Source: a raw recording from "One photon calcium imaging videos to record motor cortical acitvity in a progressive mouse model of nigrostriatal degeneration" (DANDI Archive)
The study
The authors image primary motor cortex (M1) repeatedly, at several ages, in MitoPark mice, which gradually lose nigrostriatal dopamine neurons, and in control mice, during a reach-to-grasp task.

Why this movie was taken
It is one of many sessions collected to compare M1 activity across ages and genotypes; nobody chose it for what it shows, so it may be uneventful. It shows MitoPark mouse ncb1841 at the 14-week age point, freely moving; no reach times are given. Virally delivered CaMKII-GCaMP6f labels excitatory neurons, listed as layer 5 intratelencephalic cells, and brightens as calcium rises. A head-mounted one-photon microscope views M1 from the side through a prism lens. Left: fluorescence with out-of-focus glow; any vessels look dark. Right: same field, local dF/F (-0.2% black to +3.0% white) with field-wide changes removed, zeroed at each pixel's 25th percentile; active neurons appear as bright spots, but vessel edges can also show with motion or width changes. The clip is a 59.45 s excerpt (171 frames); 7 raw 20 Hz frames are averaged per frame, about 0.35 s, blurring faster events. No motion or bleaching correction; scale not recorded; the picture may be rotated or mirrored.

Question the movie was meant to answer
Which M1 neurons show calcium activity during the session, when and where, and does such activity differ with age and dopamine loss?

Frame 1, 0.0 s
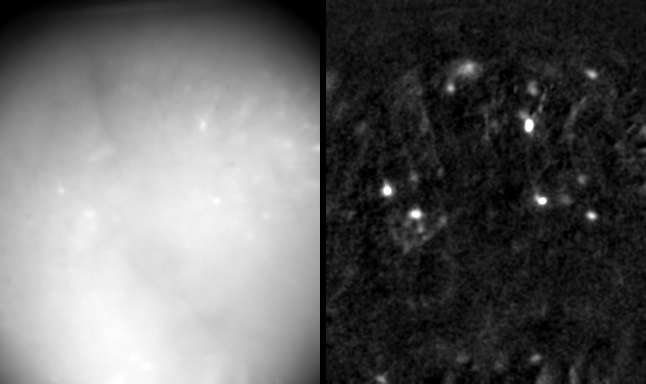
Excitatory neurons of primary motor cortex carry GCaMP6f here, listed as layer 5 intratelencephalic cells, which project to other cortical areas and to striatum. When such a cell fires a burst, calcium enters through voltage-gated channels and the indicator brightens, then dims over a few hundred milliseconds or longer as calcium is cleared, so each 0.35 s frame reports recent bursts rather than single spikes. Dopamine normally tunes M1 excitability, acting directly on its receptors there and through the wider motor circuit (PMC8525657). MitoPark dopamine neurons lose mitochondrial transcription factor A and degenerate slowly. In other MitoPark mice the striatal dopamine terminals are already markedly reduced by 12 weeks (PMC6940785), so a substantial loss is likely at 14 weeks, though this movie cannot show how far it has gone. The question is which M1 cells fire, and when.

At this moment activity is sparse: four compact, soma-sized sources stand well above their own baselines, with several weaker ones scattered among many silent or unlabelled cells. Thin streaks rising from the brightest cell are not safe evidence of dendrites: the tissue is displaced slightly in this frame, and the streaks largely disappear once that shift is allowed for. The broad, softer patches are probably cells or neuropil out of focus. Most raw fluorescence is diffuse glow from out-of-focus labelled tissue, so it says little about firing. One frame cannot tell whether these cells have just fired or are already decaying.

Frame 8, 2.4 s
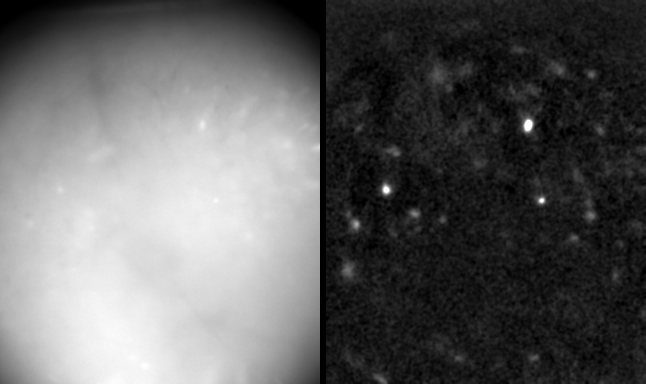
Most of the cells active at the start are now falling quiet, while a few others are becoming active. The cell beside the faint ring-shaped cluster and the weaker sources on the opposite side fade over about two seconds without rebrightening, as expected if bursting has stopped or slowed and pumps and exchangers are clearing calcium. The small bright cell below the brightest one also dims. The brightest cell stays at the top of the display range, but in the raw fluorescence, which is not clipped, it peaks near 0.7 s at about 11% above its baseline and is already declining slowly. That is much slower than GCaMP6f alone would fade, so it is probably still firing at a falling rate. Meanwhile, two soft sources near the field's edge brighten at different times, suggesting staggered recruitment rather than one synchronous volley.

The streaks sharpened across much of the field and then vanished together while the brightest soma stayed bright, so brief tissue motion at vessel or tissue edges explains them. The early dimming of the weaker sources is the same once that shift is allowed for, so it reflects falling calcium.

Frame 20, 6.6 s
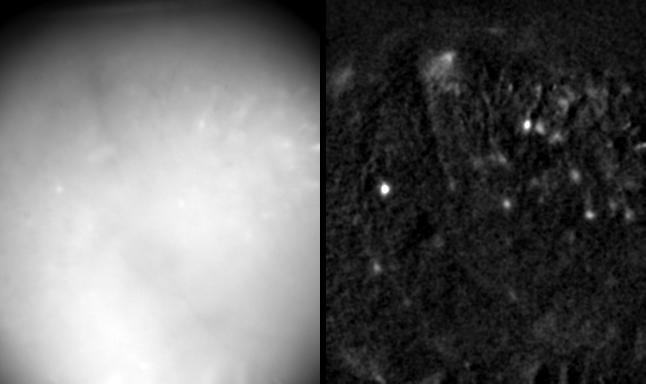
Activity is passing from one set of excitatory cells to another while two cells stay active. A soma below the brightest cell gives a clear transient: it appears by 3.1 s, peaks near 4 s and fades over the next two to three seconds, fitting a brief burst followed by slower calcium clearance and indicator unbinding. Its small neighbour, already fading, is nearly gone by 5.2 s. A cell toward the near edge brightens to 3.1 s, dims and brightens again more strongly at 5.6 s, probably two separate bursts, and new sources appear beside the brightest cell at 5.9 and 6.6 s. A soft patch near the surface, probably out-of-focus cells or neuropil, comes up by 3 s and stays active to 6.6 s. Such staggered timing argues against one shared volley, though no behaviour is available to link it to reaching.

Both persistent cells are clipped, but their raw fluorescence separates them. The brightest keeps falling, to half its peak by 5.6 s, as its bursting wanes, while the other rises again near 3.1 and 5.9 s, which suggests renewed bursts.

Fine paired streaks return at 3.8 s, vanish, then recur from 4.9 s, along with a long edge beside the dark vessel. They follow displacement of the tissue by under a pixel; the compact sources among them remain when that shift is allowed for, so they are probably active cells.

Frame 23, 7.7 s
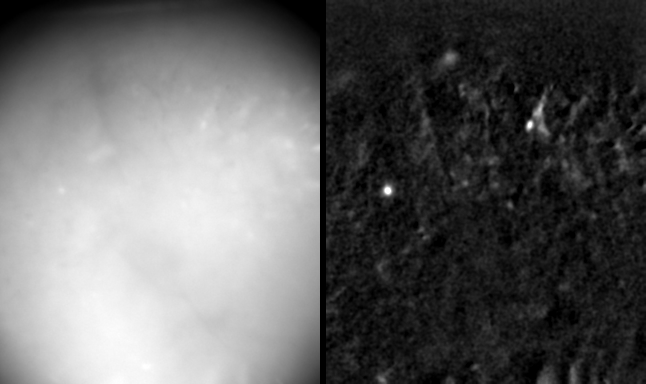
The neuron beside the brightest cell is now the main newcomer, and it may show its apical dendrite as well as its soma. It began brightening near 6.3 s, and by 7.0 s a short tapered process rises above it. Both persist at 7.0 and 7.3 s, when most of the other streaks have faded, and the process remains when the tissue shift is allowed for, so it is a reasonable candidate for a dendrite. Calcium could enter it through backpropagating spikes or local dendritic input, but 0.35 s frames cannot separate these. At 7.7 s the soma itself is already dimming while a compact spot brightens partway up the process. That could be a dendritic segment with its own calcium entry, but an overlapping second cell is at least as likely.

Elsewhere activity is waning: several small somata and the broad patch near the top of the tissue dim over about a second, leaving a smaller compact source in the patch's place. The fastest loss of streaks, before 7.0 s, is a change in tissue position rather than calcium clearance. The two persistent cells remain bright, though the brightest is still declining.

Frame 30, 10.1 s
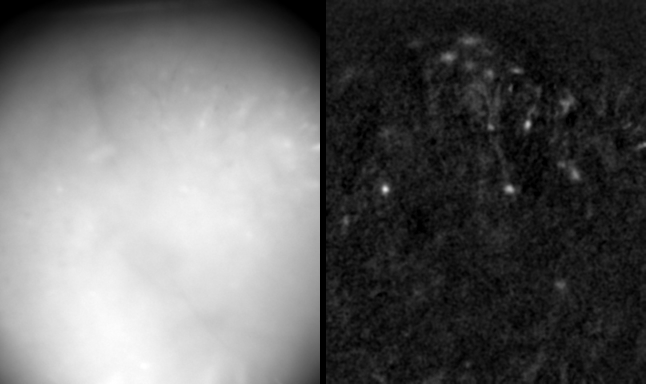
Activity is rising again, and excitatory cells are recruited in sequence. The compact spot just above the brightest cell becomes a distinct source, strongest at 8.0 to 8.4 s, then fades over the next second or so. A paired source on the far side of the brightest cell brightens from 8.0 s, peaks around 8.4 to 9.1 s, then fades. A compact central soma, with softer signal above it, appears between 8.4 and 9.1 s and has lost most of its signal by 10.1 s, fitting a short burst followed by calcium clearance. Sources near the top of the tissue come up over the same period and last longer; they could be shallow somata or superficial dendrites in cross-section.

The newest event is a deeper soma, faint at 9.4 s, that brightens sharply at 10.1 s with a thin process rising from it. The process remains faintly visible when the tissue shift in that frame is allowed for, so it is probably its apical dendrite. The forked lines higher up weaken then and may be vessel edges.

The neighbour I credited with a dendrite fades by 9.1 s while the spot above it outlasts it, so the spot more likely belongs to another cell. Both persistent cells now look weaker, probably reflecting reduced firing.

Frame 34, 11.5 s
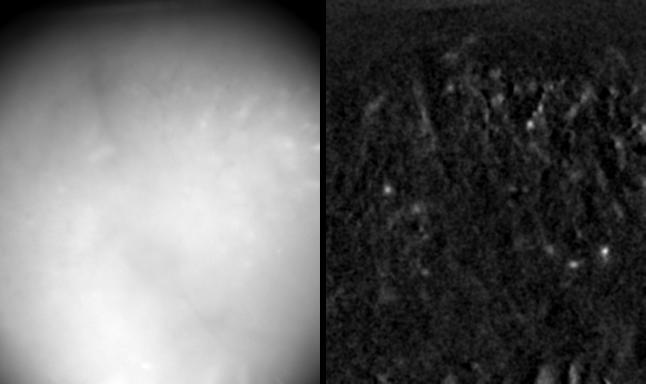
Activity is moving to a deeper group of excitatory cells as the shallower sources quiet. Three compact somata come up in a staggered order: one is faint at 10.5 s and clear by 10.8 s, its neighbour follows, and a third joins at 11.2 s. Two remain bright at 11.5 s, while the third is already dimming. Their closeness in time could reflect shared input, but one episode cannot establish that. Nearer the surface, another source brightens at 10.8 to 11.2 s, then weakens, probably after a short burst.

The soma that peaked at 10.1 s fades steadily and is nearly gone by 11.5 s, as expected when firing stops and calcium is cleared. Its process fades into the noise within one frame, although the tissue position is the same in both frames, so displacement does not explain the loss. A thin dendrite clearing calcium faster than its soma would, and in other layer 5 neurons dendritic transients do rise and decay faster than somatic ones (PMC6974354). One faint frame is still weak evidence.

At 11.5 s both persistent cells shift together and streaks return, so the beaded process above the brightest cell, though still aligned with it, is probably exaggerated by motion.

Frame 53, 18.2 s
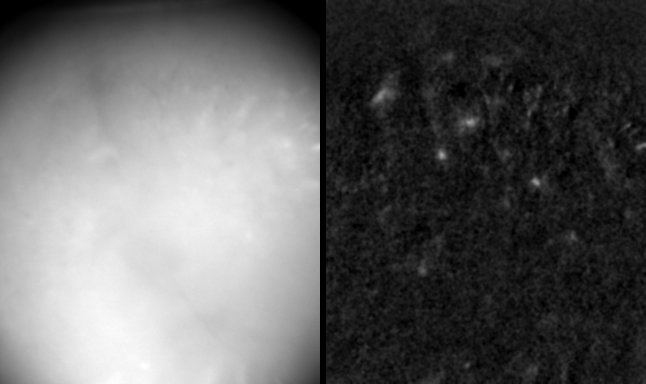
Excitatory activity moves from the deeper group to a cluster near the surface, ebbs, then reappears in different cells. By 12.6 s the deep somata have nearly faded while two shallow sources are bright; neighbours join by 13.6 s, and most are fading by 14.7 s. One broad source, probably a soma slightly out of focus or several overlapping cells, peaks near 14.3 s, dims by about half at 15.0 to 15.7 s and rises again at 16.1 s before declining, which suggests repeated bursting rather than one brief burst. After a quieter moment at 17.1 to 17.8 s, when only a few sources stand out, several new ones appear at 18.2 s, including two compact somata. Shared input could group such cells, but their identities change between episodes.

Both persistent cells decline and neither stands out by 18.2 s, consistent with reduced firing and calcium clearance.

The beaded process I treated as a possible dendrite remains when its soma is dim at 17.1 s and strengthens with the other streaks, so a displaced vessel or tissue edge now seems likelier. A compact source at its upper end at 12.2 to 13.3 s outlives the shift correction and is probably a separate active cell.

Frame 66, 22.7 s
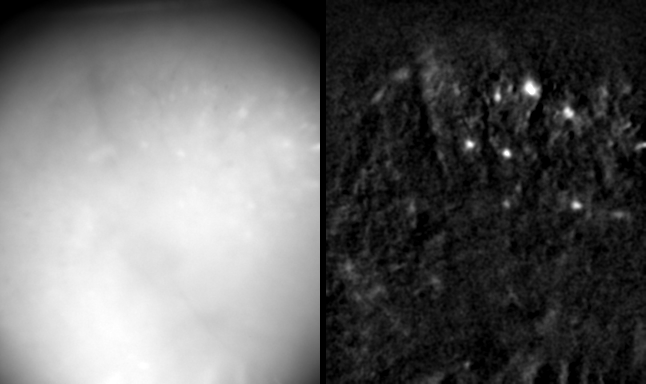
Excitatory cells in the middle and shallow tissue are being recruited again, in overlapping turns. By 18.9 s two somata, one directly below the other, become active together but then diverge. The deeper one is brightest near 19.2 s and fades over about three seconds, fitting a short burst followed by calcium clearance. It lies exactly where a soma burst near 4 s, so this is probably the same cell firing again. The upper one rises with it, dips by 19.9 s, then climbs to a higher peak at about 21.3 s before weakening, so it probably fires at least two bursts. A similar onset therefore does not mean shared firing throughout.

From 22.0 to 22.7 s several more somata brighten, four of them sharply, as earlier sources fade. Streaks and dark edges return at the same time, but the tissue has already shifted by 21.7 s and holds its new position, and the rises remain when that shift is allowed for. They are therefore mostly real calcium entry, and shared input could recruit these cells together.

At 19.6 s a tapered process rises from a soma-like base while the background is quiet, then disappears by 20.3 s. It is a better apical dendrite candidate than the earlier beaded process.

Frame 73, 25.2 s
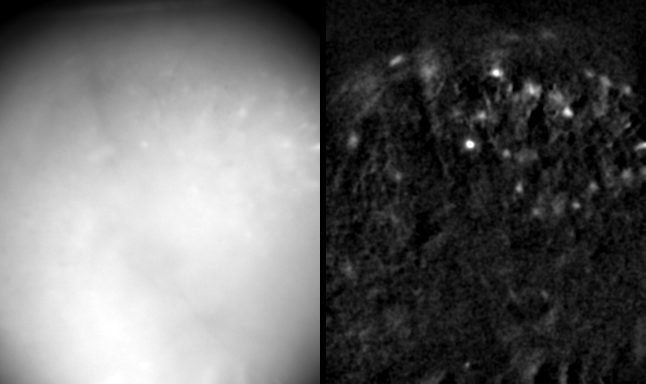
Excitatory cells recruited together around 22 s now follow separate courses while many more join, so this becomes the busiest stretch so far: about 15 distinct sources at 22.7 s grow to more than 20 by 25.2 s. Of the four that rose sharply, the largest shallow source and the small lateral one peak near 23.1 s and then dim, the other shallow one near 23.8 s, and the mid-depth soma goes on rising to about 24.5 s and is still near the top of the display range at 25.2 s. That last cell probably keeps bursting while the others slow and clear their calcium. Its mid-depth neighbour, active since 18.9 s, fades steadily throughout. The raw spots agree, so these differences are not products of motion.

Other cells take over in sequence. A shallow soma emerges by 23.8 s and is bright by 24.8 s, and one near the opposite edge peaks at 24.1 s. Below the mid-depth pair, a soma rises from about 23.4 s and is still visible at 25.2 s, while a deeper neighbour, absent at 23.8 s, is clear at 24.5 s and fading by 25.2 s, fitting a brief burst. The branching lines and dark gaps among the shallow cells probably reflect vessels or displacement.

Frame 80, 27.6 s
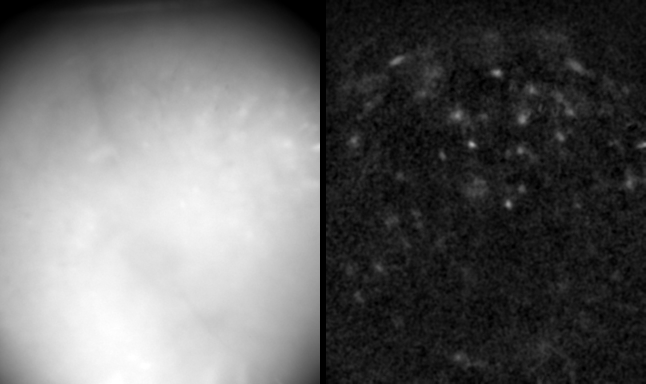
Excitatory cells across shallow and mid-depth tissue take brief, overlapping turns while the strongest earlier cells wind down. The number of active sources is highest near 25.5 s, about 25, then falls to roughly half. The mid-depth soma I described as repeatedly bursting stays very bright to 25.5 s, then dims over about two seconds; the bright shallow soma follows, mostly after 25.9 s. Both probably fire less while pumps and exchangers clear their calcium.

Meanwhile a deeper soma, absent at 25.9 s, is bright by 26.6 s and fades steadily after, the fast rise and slower decay expected of a short burst. It sits where a soma fired near 4 and 19 s, so the same cell has probably returned. Another small group lights up by 26.6 s, but two shallower somata keep rising to about 27.3 s before weakening, so recruitment is staggered. A soft patch that emerges only at 27.6 s is probably out-of-focus cells or neuropil.

The streaks largely disappear by 25.9 s while the compact shallow spots remain, which strengthens the case that those spots are active cells. Their dimming is the same when the tissue shift is allowed for.

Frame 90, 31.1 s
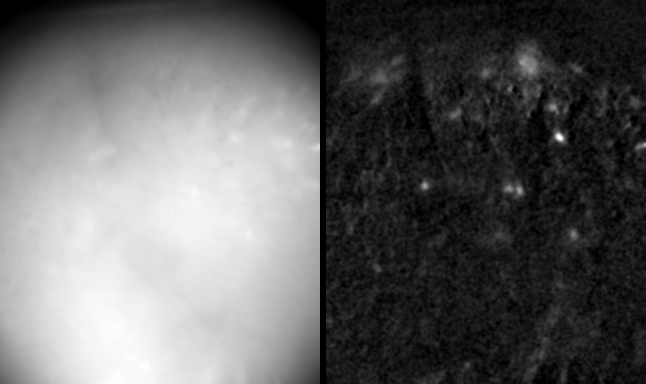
Excitatory activity narrows from many brief participants to one strongly active soma, while new cells join around it. This shallow soma is weak at 27.6 s, climbs steeply by 28.7 s, peaks at 29.4 s, dips slightly and peaks again at 30.4 s before starting to decline. A matching compact raw spot supports real calcium entry, and the double peak suggests repeated bursting. From 28.7 s it carries a tapered process, clearest at 29.4 s when streaks are sparse, probably its proximal apical dendrite. The process seems lost at 30.1 s, but a shorter stub is still there when the tissue shift is allowed for, so it shortens gradually as the soma's signal falls.

Most sources active at 27.6 s fade by 29.4 s. Two mid-depth somata then brighten; one is nearly gone by 30.1 s, while the other persists and is joined by an adjacent source by 31.1 s. The soft patch first noted at 27.6 s fades, returns at about 30 s and disappears again, consistent with repeated activity in out-of-focus cells or neuropil. A broader superficial patch grows from 30.4 s, and another compact soma appears by 31.1 s. The dark wedge and streaks then probably reflect vessel displacement.

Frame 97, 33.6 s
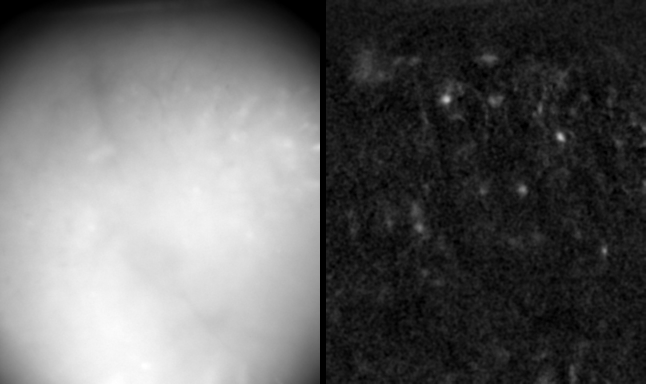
Excitatory activity passes from the superficial patch to a new set of shallow and deeper cells, while the strongly active soma winds down. The patch is bright to 31.5 s, becomes an elongated band and is nearly gone by 33.2 s. It outlasts the streaks, which largely clear by 31.8 s, so it probably includes real calcium in out-of-focus cells or superficial dendrites. Across the shallow tissue, a soma visible by 31.8 s peaks near 32.5 s with a softer neighbour, then declines slowly. A deep soma, faint at 32.2 s, peaks at 32.9 s and is already fading at 33.2 s, fitting a short burst. It lies where the brightest of the deep group fired at 11.5 s, so that cell has probably become active again.

The adjacent mid-depth pair dims together by 31.8 s, but only one member brightens again by 32.9 s. That points to a second burst in that cell alone, even if the pair shared earlier input.

The sustained soma still looks bright, but its raw signal has fallen to about half its peak by 31.5 s. It rebounds briefly at 32.9 s, perhaps with one more burst, and weakens again by 33.6 s.

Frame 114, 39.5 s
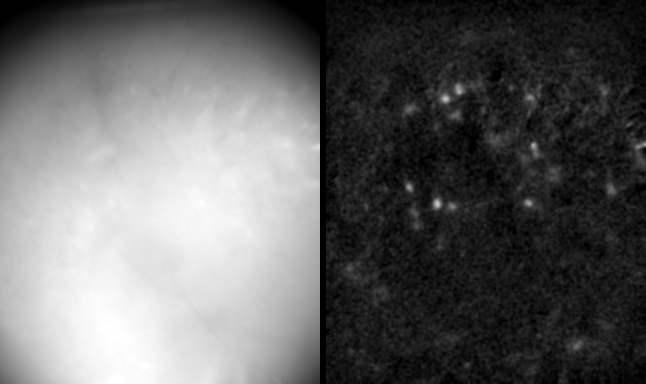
Excitatory activity hands over between near neighbours at mid-depth, while one shallow soma becomes active again after a pause. The two brightest cells at 33.6 s dim first. A mid-depth soma then comes up by 33.9 s, peaks at 34.3 s, dips and peaks higher at 36.0 s, probably two bursts, and weakens as an adjacent soma becomes strongest by 38.8 s. Another beside that one is clear at 39.5 s. Shared input could reach this group, but the staggered timing argues against one common volley. The first of these lies where one of the four dominant somata was active at the start, so it is probably the same cell.

Across the tissue, a shallow soma flares briefly at 36.7 s. Another soma rises from 37.4 s, peaks near 38.5 s and is fading a second later. The thin process rising from it at its peak is a good apical dendrite candidate, because streaks elsewhere are sparse then. The forked line among the shallow cells, present to 36.4 s without a soma that tracks it, is more likely a vessel edge.

One of the two early shallow cells, weak since 34.6 s, rebrightens from 38.8 s beside a newly active neighbour, suggesting a second burst. Striping near the tissue's lateral edge at 39.5 s points to some motion.

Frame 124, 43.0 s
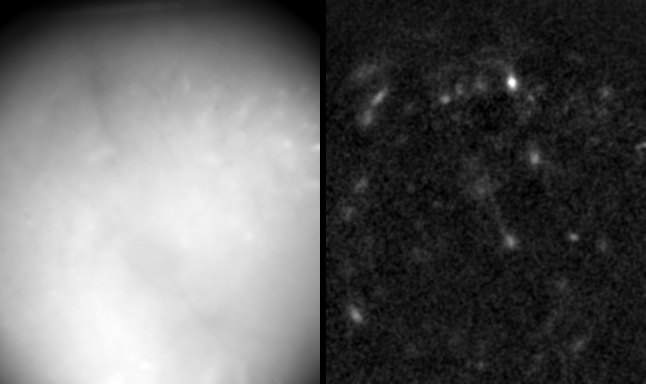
Excitatory activity ebbs to a lull around 42 s, then resumes in different cells. Two shallow somata are strongest at 40.2 to 40.6 s and fade slowly. At mid-depth, one of two neighbours dims as the other rises slightly at 40.2 s, then both are nearly gone by 42.0 s. That continues the handover I described, with bursting probably stopping as calcium is cleared.

During the lull, a deeper soma comes up by 42.0 s with a thin process rising from it, and both strengthen by 43.0 s. They brighten together, and streaks elsewhere are sparse, so this is the longest convincing apical dendrite candidate so far. The soft patch near its upper end could be an out-of-focus branch or another cell.

By 43.0 s a shallow soma, only faint at 42.3 s, is the brightest source, with a matching raw spot, fitting a fresh burst. A deep soma near the lateral edge also strengthens. The elongated sources above it could be dendrites, elongated somata or a vessel edge.

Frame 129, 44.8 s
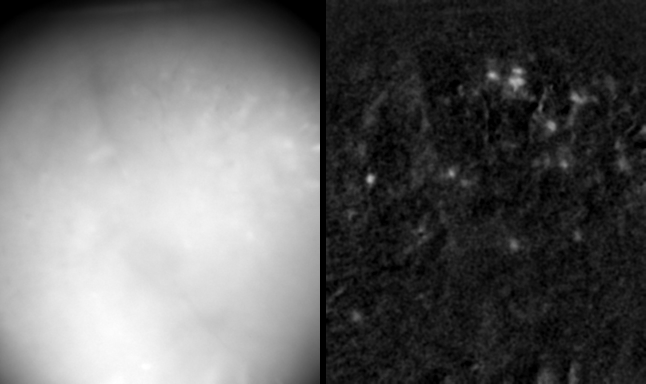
Excitatory activity passes from a single shallow soma to a tight group around it. That soma dims from 43.4 to 44.1 s, probably as bursting slows; then sources appear above and over it at 44.4 s, and another lights up beside them by 44.8 s. The overlap leaves it unclear whether the first cell fires again. A compact soma toward the lateral edge emerges at 43.7 s and holds from 44.1 s, while one beside the forked streak brightens by 44.8 s. Streaks and striping from 43.7 s indicate displacement, but they are already steady when these cells rise, so calcium entry is likelier.

The deep soma stays visible as its process shortens. When the tissue shift is allowed for, the far part of the process is lost by 44.1 s while the stretch next to the soma outlasts it, dimming with the cell. That supports faster calcium clearance in the thinner, more distant dendrite, as dendritic transients decay faster than somatic ones in other layer 5 neurons (PMC6974354), though a weak signal would also sink into the noise there first. The soft patch at its upper end peaks at 43.4 s, then leaves two compact spots that outlast the long process. The patch therefore probably included other cells, rather than only that neuron's branches.

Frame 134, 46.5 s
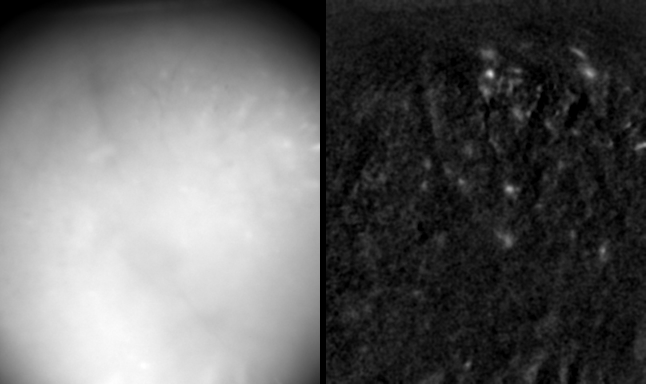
Excitatory activity shifts within the shallow group and passes along neighbouring mid-depth cells. The soma that joined the group at 44.8 s brightens sharply by 45.1 s and stays strong to 46.2 s, suggesting sustained or repeated bursting, while the paired sources beside it fade slowly as calcium is cleared. At mid-depth, one soma dims as two flanking sources rise from 45.1 s; the more compact one peaks first, near 45.5 s, and the broader one near 45.8 s. A further soma, faint at 45.8 s, is bright by 46.2 s. Shared input could engage these neighbours, but their peaks are staggered.

Streaks largely clear by 45.8 s, yet the soma beside the fork remains and dims gradually, which supports real calcium activity there. The deep soma's signal broadens at 46.2 s, perhaps as an overlapping cell joins. At 46.5 s streaks and dark gaps return, but the lateral superficial soma, its elongated companion and a new deep spot all remain when that shift is allowed for, so they are probably active. The superficial soma and the deep spot each sit where a cell has been active before, near 0.7 and 24.1 s and near 11.5 and 32.9 s respectively, which fits the same cells bursting again.

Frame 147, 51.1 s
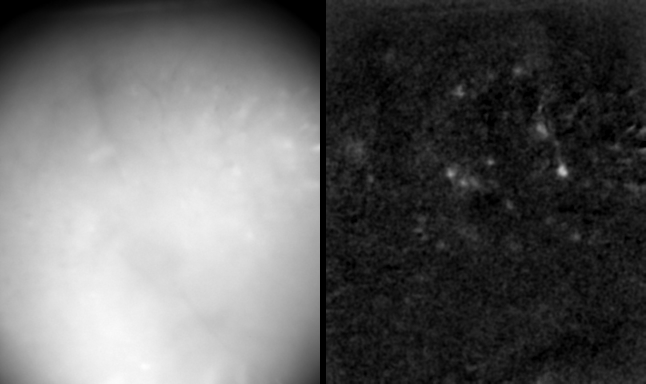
Excitatory activity drains from the superficial group into a relative lull near 49 to 49.7 s, then returns mostly in different cells. The lateral superficial soma peaks at 47.2 s and is still visible at 49.0 s, while its elongated companion fades sooner. As these wane, a neighbouring superficial soma peaks at 48.3 to 48.6 s and then dims, fitting a short burst.

Another shallow soma, faint at 46.9 s, brightens by 47.6 s and holds a nearly level signal to 50.4 s before easing at 51.1 s, probably reflecting sustained or repeated bursting through the lull. A mid-depth soma and a deeper one are bright at 50.0 to 50.4 s and largely gone by 51.1 s, fitting short bursts.

At 51.1 s a neighbouring pair and a more lateral soma take over. The lateral soma has a matching raw spot and a thin process, visible from 50.7 s, running up to another active source. Process and soma brighten together, so the lower segment is probably apical dendrite. The source at its upper end rises in step with the soma and could be a hot spot on the same dendrite or a second cell. The line above that overlaps a streak seen earlier without this soma and is more likely a vessel edge.

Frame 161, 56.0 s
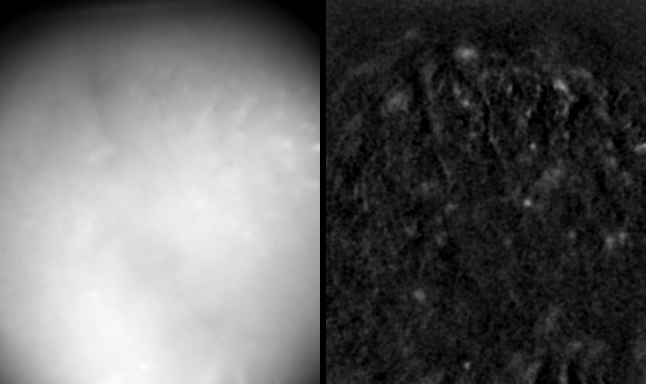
Excitatory activity briefly broadens, collapses within about a second, then resumes in only a few cells. A superficial soma, the one that fired near 48.3 s, brightens abruptly at 51.4 s and is strongest at 51.8 s, while central, mid-depth and deeper somata join the earlier pair and the lateral soma. Most are weak or gone by 52.8 s, fitting short bursts followed by calcium clearance. Shared input could explain the overlap, though streaks are sparse then, so motion is an unlikely cause.

A small deep lateral soma, at the place already active at 46.9 s, peaks at 52.8 s as the others fade, and soft patches on the opposite side last to 53.5 s, probably out-of-focus cells or neuropil. At 55.3 s one compact source flares, with a faint process running deeper. It may be a soma, or a dendritic segment of a deeper cell, and it has dimmed by 56.0 s.

The upper streak near the lateral soma returns at 53.5 s without that soma, supporting a vessel edge. At 56.0 s a mid-depth soma is present and a deeper one, emerging from 55.6 s, strengthens. Widespread streaks return, but a superficial patch and a lateral shallow source had already risen at 55.3 to 55.6 s, when displacement was smaller, so these are probably active too.

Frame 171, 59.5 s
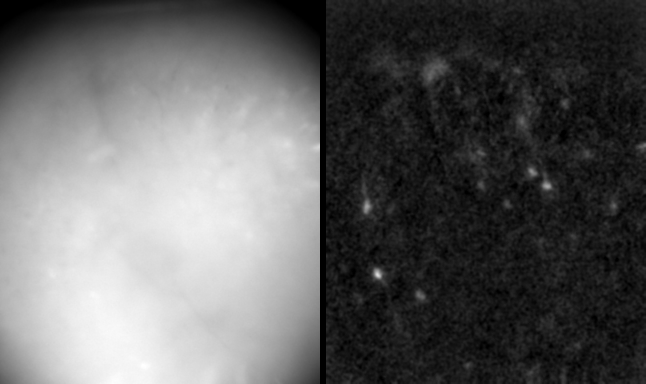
Excitatory activity moves from shallow tissue to a few mid-depth and deep cells, with one soft superficial patch brightening late. By 56.7 s the streaks have cleared while the superficial patches and several compact shallow sources remain, which confirms them as real calcium signals. One shallow source flares by 56.7 s, peaks at 57.0 s and fades over about two seconds; it is the soma that fired near 48.3 and 51.4 s, so one cell has burst three times in ten seconds. A mid-depth soma bright at the same time is nearly gone by 58.4 s, fitting a short burst followed by calcium clearance.

Near one lateral edge, a soma is clear by 58.4 s and a deeper neighbour, with a matching raw spot, strengthens to 59.1 s and stays bright. The upper one's tapered process at 59.5 s, when streaks are sparse, is a good apical dendrite candidate. The deep soma that emerged around 56 s declines only slowly, suggesting repeated bursting. Two adjacent mid-depth somata are bright by 59.5 s, perhaps through shared input.

Sparse, shifting recruitment recurs throughout, with some cells returning several times, but this excerpt alone cannot link it to reaching, age or dopamine loss.

